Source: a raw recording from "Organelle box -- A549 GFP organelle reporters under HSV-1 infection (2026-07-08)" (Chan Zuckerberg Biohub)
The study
The collection films live A549 human lung adenocarcinoma cells, each well carrying one GFP organelle marker, either uninfected or infected with mCherry-tagged herpes simplex virus 1 (HSV-1) at MOI 3, so that organelles and cells can be compared over time. For this marker there are 18 uninfected and 32 infected fields.

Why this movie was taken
It is an uninfected control; no virus was added to this well. Top left: GFP-SEC61B, marking endoplasmic reticulum (maximum projection, which may not span the full cell depth). Top right: label-free phase, one plane. Bottom left: the viral mCherry channel, one plane, which would report infected cells. Bottom right: Hoechst (DNA), one plane. Spinning-disk confocal, 0.351 µm per pixel. There are only 7 frames, at 0, 3, 6, 9, 12, 15 and 18 h after virus was added to the infected wells; cells can move, divide or detach unseen between frames. Fluorescence is shown with gamma 0.7 and fixed contrast, and the brightest parts can saturate. Bleaching, drift and focus are uncorrected. The field was not chosen for what it shows and may be uneventful.

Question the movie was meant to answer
Without virus, do the ER signal, cell shape, cell number and nuclei change over 18 h, and if so how?

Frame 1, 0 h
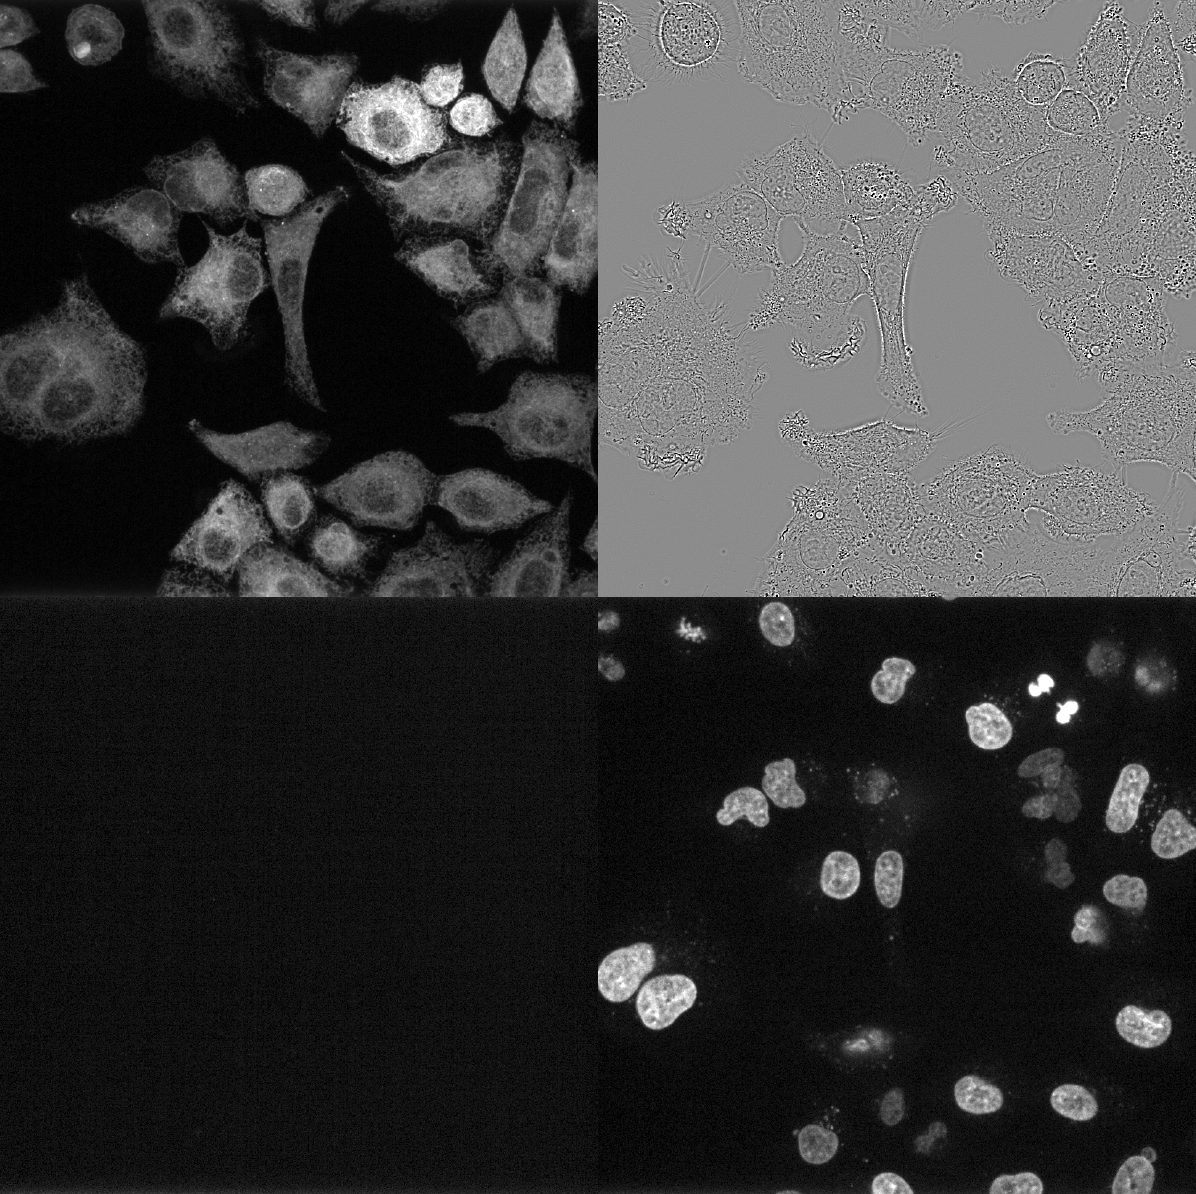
These are A549 cells, a lung adenocarcinoma line that crawls and divides on the dish. GFP-SEC61B labels a tail-anchored subunit of the Sec61 translocon, through which new secretory and membrane proteins enter the ER, so the marker also outlines the nuclear envelope, which is continuous with the ER. Elsewhere, HSV-1 is known to rework nuclei and their envelopes and round cells up; this well shows what growth, movement and time in culture do without it.

At the start the population is subconfluent and mostly healthy. In spread cells the ER is dense around the nucleus and thins into a lacy network toward the edge, while the nuclei appear as darker ovals. Expression varies several-fold between neighbours, so brightness alone says little about ER state. Shapes range from a long spindle cell to two broad cells that are already multinucleate: one holds two nuclei, and one bordering the ER-bright group holds about four overlapping, dim nuclear profiles. Both are probably products of failed cytokinesis, though fusion is possible. One rounded cell near the upper left, held by retraction fibres, has clumped chromosomes and is in mitosis, probably prometaphase. Two small, round, ER-bright neighbours at upper right hold compact, intensely stained lobed DNA, so they could be newly divided daughters or dying cells. Some dim nuclei probably lie outside the single Hoechst plane. The mCherry channel is empty, as expected.

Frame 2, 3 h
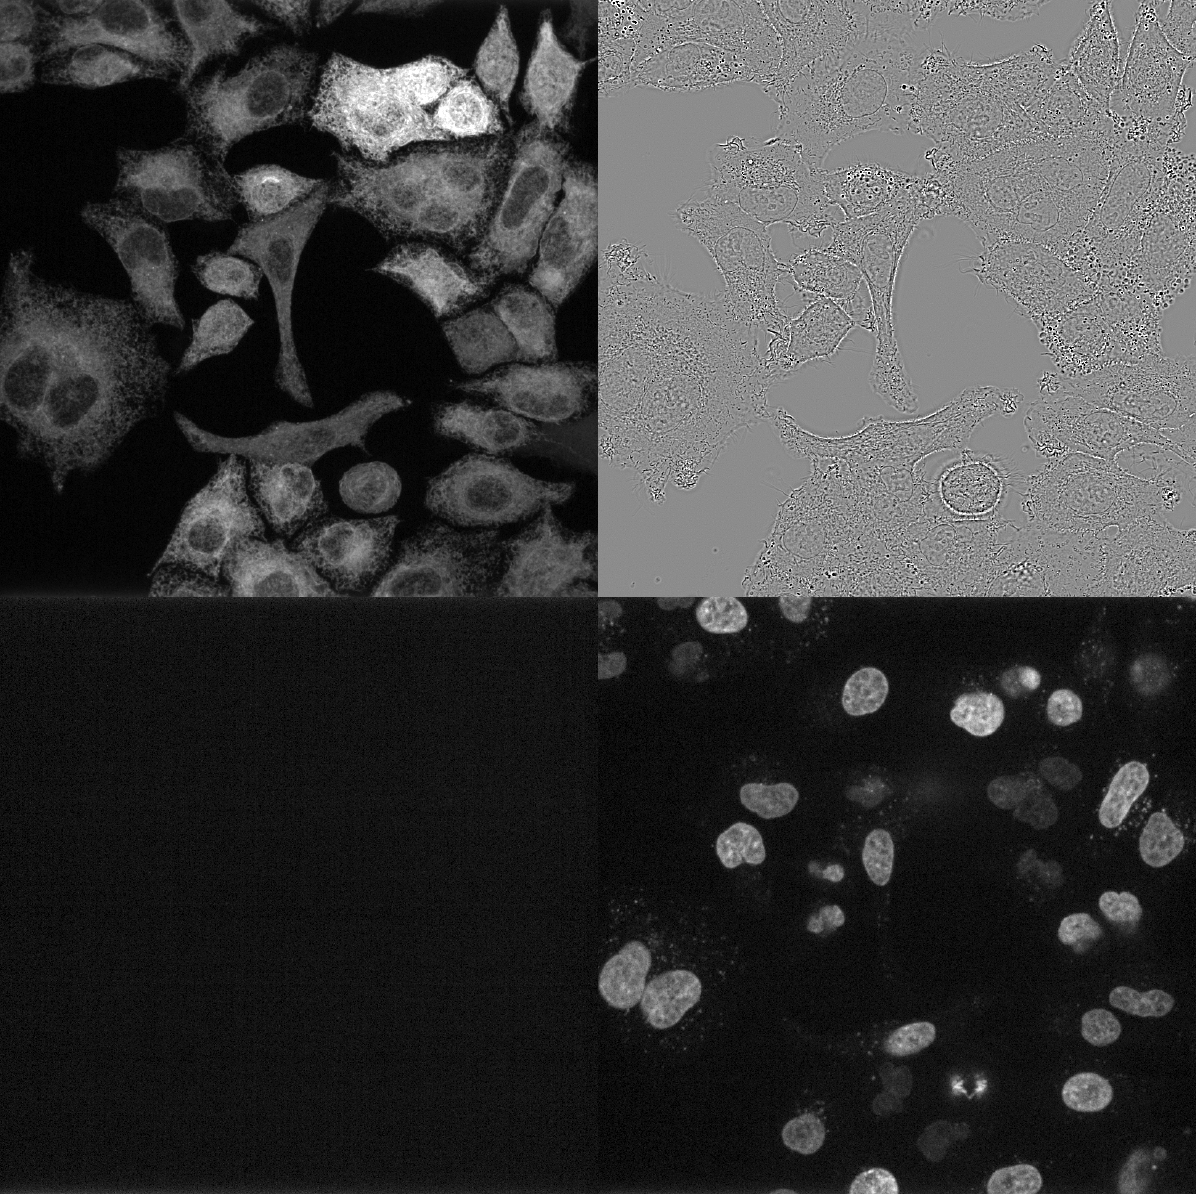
Without virus, the population keeps dividing and crawling. The two small ER-bright cells at upper right now contain broader, paler interphase-like nuclei and have settled against their large ER-bright neighbour, so the compact DNA at 0 h was most likely late-mitotic chromatin in new daughters; dying cells would not be expected to decondense it.

The single cell beside the spindle-shaped one has been replaced by two small cells with small nuclei, a probable division between frames. Near the right edge, one cell is likewise now two, though migration could also explain this. The prometaphase cell is gone, and flat cells occupy its place, which suggests it finished mitosis, but its daughters cannot be assigned.

In the lower cluster, a formerly elongated cell has rounded up and is in probable anaphase: two DNA masses are separating with trailing strands between them, either chromosome arms or lagging chromatin. The binucleate cell persists undivided. ER in spread cells remains perinuclear and reticular, and mCherry stays empty, so rounding here is mitotic, not viral.

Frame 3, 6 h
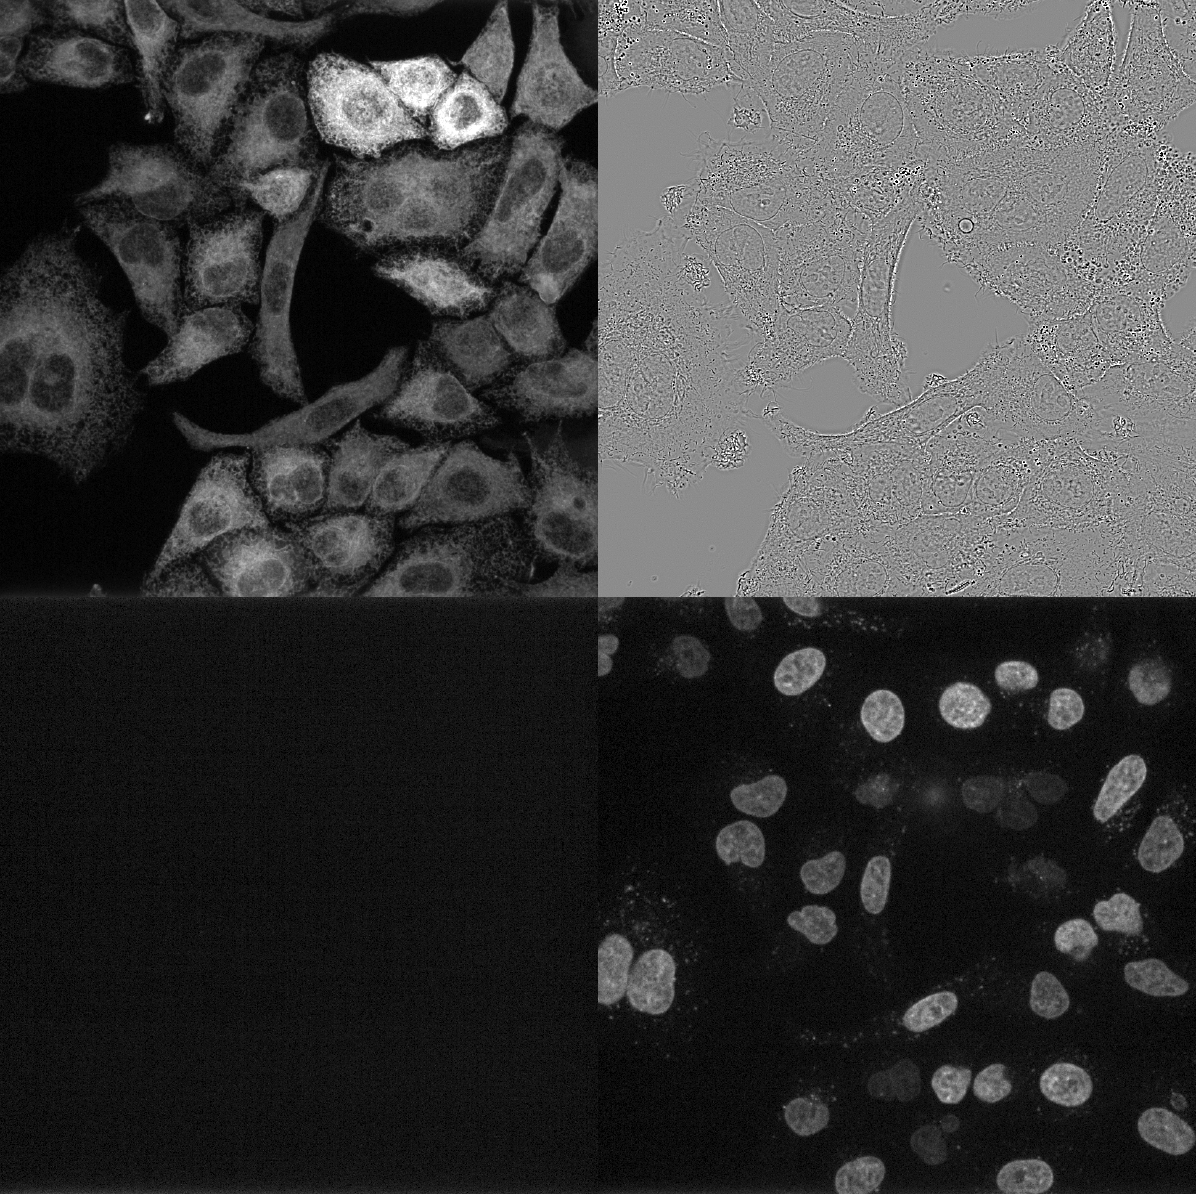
The uninfected cells are leaving mitosis and rebuilding interphase architecture. Two adjoining cells with compact, interphase-like nuclei now occupy the place of the anaphase cell, almost certainly its daughters. SEC61B outlines their nuclei again, so the rounded cell completed division and respread within 3 h. One nucleus is notched, but neither shows a detached fragment, so the trailing strands were probably mostly reincorporated.

The small pair beside the spindle-shaped cell has spread, with larger nuclei and ER extending outward as a network, supporting the division inferred earlier. The ER-bright daughters at upper right have also flattened, yet remain bright, so marker level looks like a heritable expression difference.

Crawling cells narrow the central gap: the long cell below it now meets a neighbour moving in from the right. A cell at lower right holds a small DNA body within an ER-free hole, probably a micronucleus. The large binucleate cell remains undivided, no clear mitotic figure is visible, and mCherry stays empty.

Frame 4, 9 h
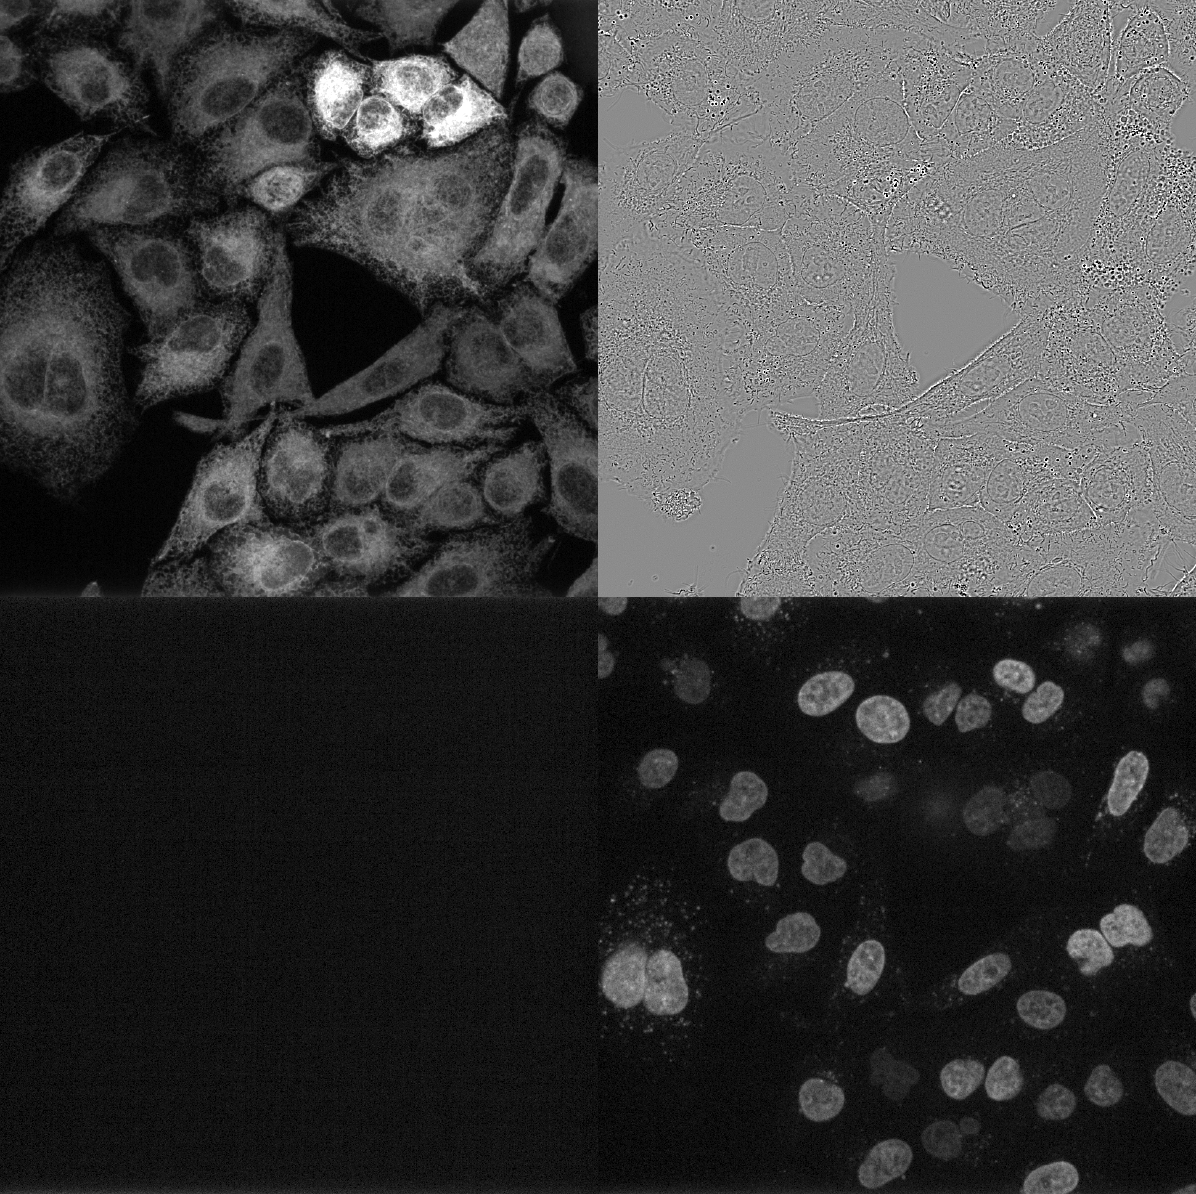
The uninfected cells are still cycling, with three probable divisions completed between frames. The large ER-bright cell has become two, turning that group from three cells into four. Its single large nucleus is replaced by two of roughly half the area, and both daughters are bright, which fits inheritance of ER membrane and marker expression. In the lower cluster, one large nucleus has likewise given way to two smaller ones, and at upper right a tapered cell is now two small round cells that have probably not yet respread.

Migration closes gaps as well. The broad multinucleate cell bordering the ER-bright group, with three dim nuclei clear in this plane, has spread into the central space, its ER reaching the new margin as a reticulum. It now covers the place of the spiky ER-bright cell beside the gap, which is no longer identifiable; that cell may have moved, been covered or detached. The spindle cell has widened at its lower end, and its nucleus has moved that way.

In the lower cluster, a cell other than the one noted at 6 h holds a micronucleus-like body in an ER-free hole, so at least two cells in this field have carried such bodies. The binucleate cell remains undivided, and mCherry stays empty.

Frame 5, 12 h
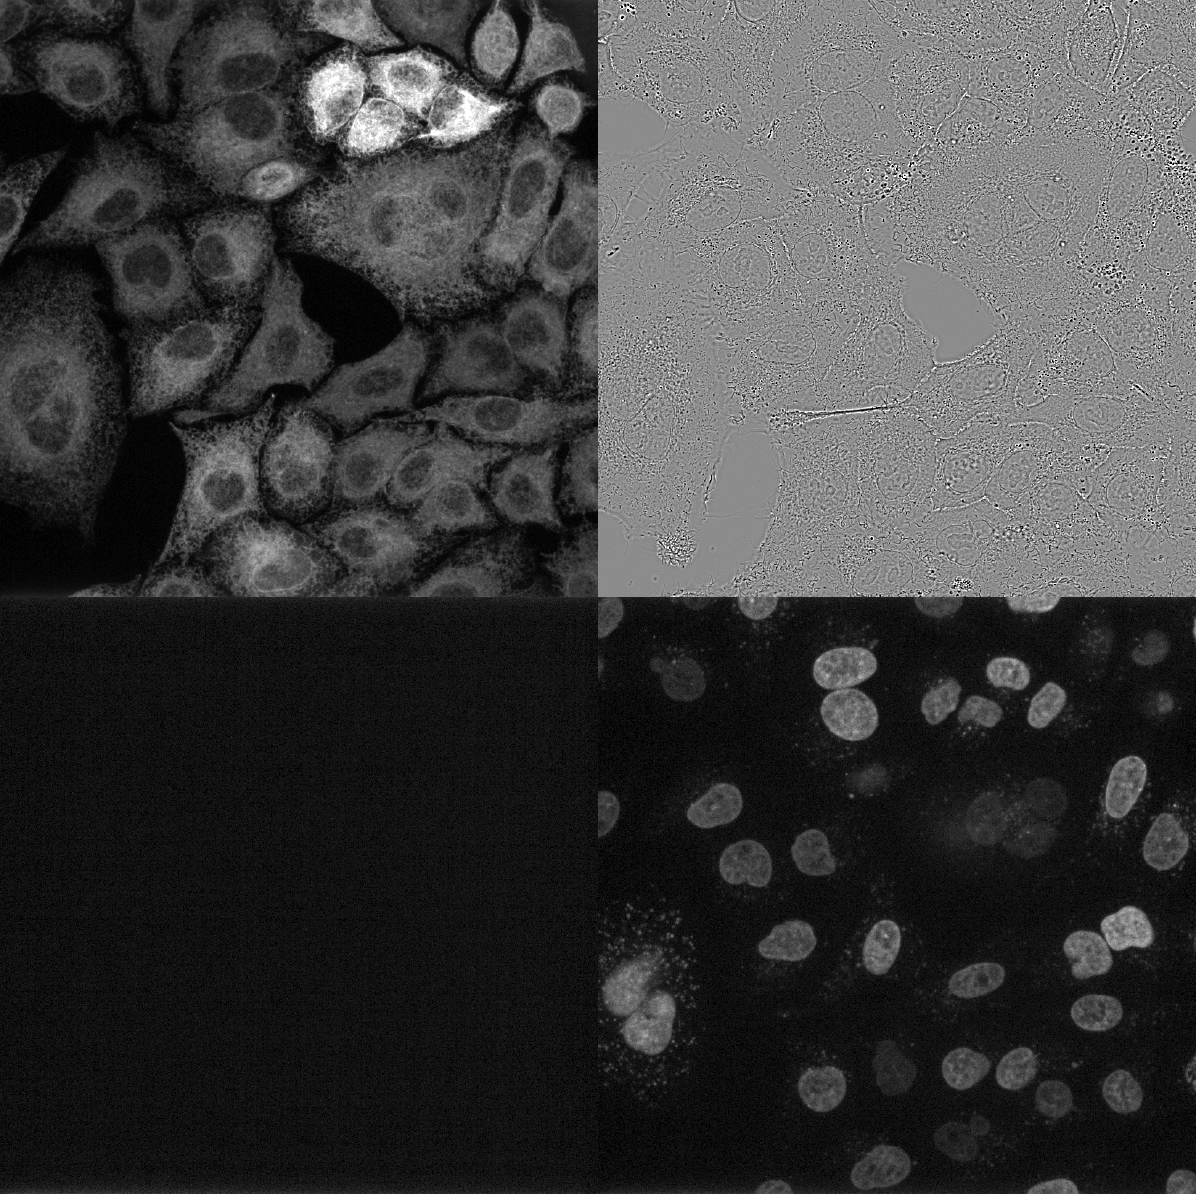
The uninfected cells spend this interval mainly migrating and respreading, closing the central gap from several sides to a little over half its 9 h area. The spindle cell has broadened into a polygon, and its nucleus has moved about 9 µm toward the open side. The long cell below has become shorter and wider around its nucleus, but in phase a thin strand still runs along the track of its trailing process, so the rear has not yet fully let go. The multinucleate cell has advanced along the opposite margin. Reticular ER fills the new territory, probably drawn along microtubules as the cells spread.

At upper right, one of the presumed new daughters has spread into a tapered shape while the other stays round, so respreading is not synchronous. The four ER-bright cells remain together with separate nuclei, supporting the earlier divisions. No mitotic figure or clear new division is visible.

The two nuclei of the undivided binucleate cell have shifted from side by side to oblique, the line joining them turning by about 50° in 3 h. Hoechst puncta around them are probably dye in endolysosomes, though mitochondrial DNA is possible. Notched nuclei and the lower-cluster micronucleus-like body persist without mCherry, so these irregularities need no infection.

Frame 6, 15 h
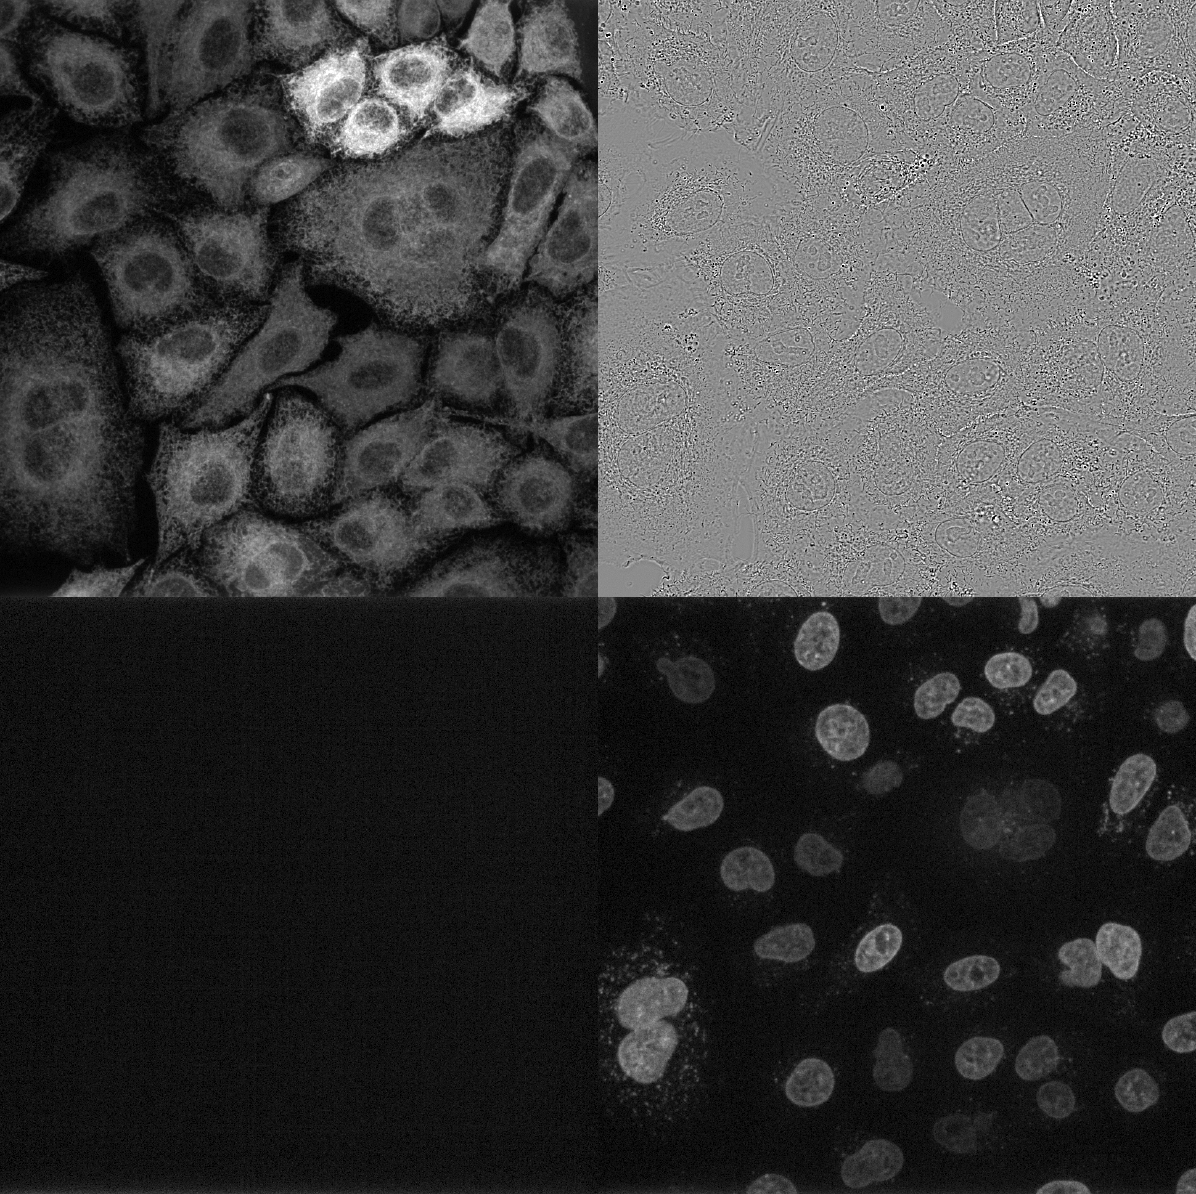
The uninfected cells have turned most of the remaining open dish into nearly continuous monolayer, by crawling and spreading rather than by any visible division. The central gap has shrunk to a sliver as the multinucleate cell and the once-long cell below extended into it, while the former spindle cell narrowed again, so its broadening was reversible. The strand left along the long cell's old trailing process is gone. The binucleate cell has spread across most of the lower-left gap, carrying reticular ER to its new margin; its nuclei remain separate and abutting, and are now stacked.

At upper right, the last round presumed daughter has flattened into a tapered cell with a clear nucleus, completing its delayed respreading. The four ER-bright nuclei look smoother and fuller, with about a fifth more area than at 12 h, consistent with growth in interphase. An elongated cell in the lower cluster has apparently slid toward the right edge, trailing a thin process.

One dim nucleus in the lower cluster, already lobed from 3 h, is now waisted, so it has changed shape repeatedly rather than being newly pinched; a weak envelope or forces from its cytoskeleton or neighbours could do this. Notches and a nuclear bud persist, with mCherry still empty.

